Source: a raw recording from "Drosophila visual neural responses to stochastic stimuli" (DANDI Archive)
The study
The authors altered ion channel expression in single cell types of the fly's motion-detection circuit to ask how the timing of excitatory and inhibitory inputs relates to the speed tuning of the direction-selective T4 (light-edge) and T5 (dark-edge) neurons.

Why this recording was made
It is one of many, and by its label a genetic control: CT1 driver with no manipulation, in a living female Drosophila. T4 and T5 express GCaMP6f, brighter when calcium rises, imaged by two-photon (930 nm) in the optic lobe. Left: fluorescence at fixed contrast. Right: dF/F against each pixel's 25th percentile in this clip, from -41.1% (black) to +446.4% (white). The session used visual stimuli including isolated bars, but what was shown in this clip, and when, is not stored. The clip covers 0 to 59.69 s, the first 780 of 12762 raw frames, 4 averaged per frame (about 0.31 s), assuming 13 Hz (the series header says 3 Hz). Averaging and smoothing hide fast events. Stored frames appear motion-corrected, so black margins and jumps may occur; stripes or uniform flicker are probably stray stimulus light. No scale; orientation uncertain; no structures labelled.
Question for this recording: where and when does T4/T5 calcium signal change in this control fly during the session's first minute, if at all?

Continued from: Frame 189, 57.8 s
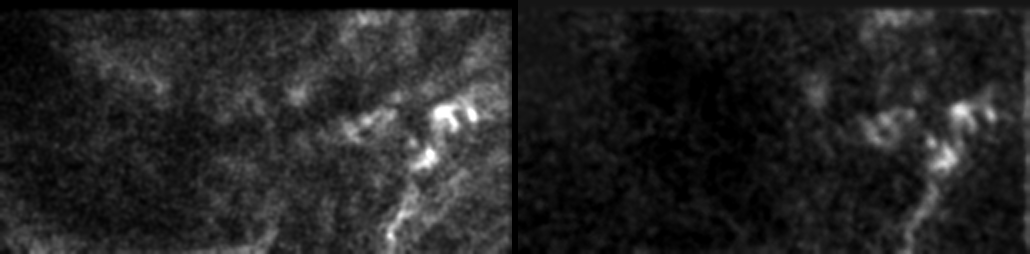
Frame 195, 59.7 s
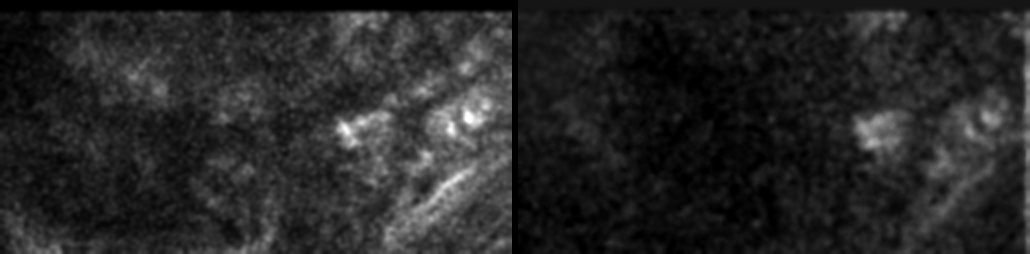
Calcium rises in the T4/T5 patch next to the clumps, farther from the fibre bundle, just as the clumps decline. The patch climbs from about 80% dF/F at 57.8 s to 170% at 58.8 s and weakens to 125% by 59.7 s, keeping a roughly ring-like outline in place. The clump nearest the bundle loses about half its signal between 57.8 and 59.7 s. The patch, the clumps and a far-edge patch form nearly the same picture as at 9.5–10.8 s, about 49 s earlier, so the same neurites probably respond to a repeat of the same stimulus. The straight oblique fibre that takes over from the winding process by about 59 s resembles the fibre that emerged as the earlier response faded; a repeated succession fits different axons active in turn better than drift.

Over the minute, T4/T5 activity beside the bundle comes in timed episodes separated by quiet. Four waves cross the processes, two toward the bundle at about 12 and 24.6 s and two away from it at about 34 and 46.5 s, and other flies share this timetable, so most of this activity is probably visually driven. Drift remains a real concern mainly for the slow fading of the lasting cluster and branched group.

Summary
T4 and T5 neurons compare excitation and inhibition arriving at different delays from neighbouring points in space, so a moving edge should raise calcium in successive columns. In this control, CT1 inhibition should be essentially intact, and such waves appear.

Beside the fibre bundle, GCaMP6f signal comes in episodes separated by quiet (about 4–8, 26–33 and 52–56 s). Clumps brighten at 9–10.5 s; a wave crosses toward the bundle at 12.0–12.9 s; a compact cluster is active at about 22–25 s, when a second wave follows the same way at 24.3–25.2 s. Waves then run the opposite way, away from the bundle, along a different band at 33.5–34.8 and 46.2–48 s, with the compact cluster active between them. At 57–59.7 s the first clumps light again in nearly the same arrangement, about 49 s later. A branched group and a forked patch nearer the lasting cluster hold long plateaus from about 11.7 and 15 s. The lasting cluster and branched group fade slowly afterwards, so slow drift probably affects that side.

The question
Yes. T4/T5 signal changes locally and in order, mainly beside the bundle, and most of this is probably visually driven (high confidence). Stimulus times are not stored, but two other control flies and two manipulated flies from this dataset show activity at nearly the same times, with waves in matching directions in most of them. Recurrence of the same neurites about 49 s apart argues against drift as the cause. Less certain are the plateaus of the branched group and forked patch, whose baselines include later, dimmer seconds, and the winding neurites of the first seconds, when the tissue does move. The clip alone cannot say which of T4 or T5 responded, nor give preferred directions on the eye or speeds in visual angle.

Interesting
1. Two waves run toward the bundle (12 and 24.6 s) and two away from it (34 and 46.5 s), each direction along its own band. The bands could be lobula plate layers tuned to opposite directions (PMC5582866). High confidence in the order, moderate in the layers. Test: map the layers anatomically and move edges in both directions.

2. Waves in the same direction are 12.3 s apart. The darkest background is brighter between the waves of each pair in this fly and most others, perhaps stray light from a bright bar or scattered fluorescence. The first wave might then be a leading light edge (T4) and the second a trailing dark edge (T5). Low confidence. Test: align to stimulus records and image T4 or T5 alone.

3. The lasting cluster loses more than half its raw fluorescence by the end, while resting tissue beside the bundle loses about an eighth. General bleaching is unlikely; local loss of focus or a slow fall in calcium could do it. Moderate confidence in the pattern, low in the cause. Test: ratio GCaMP6f to a red marker and take depth stacks before and after.

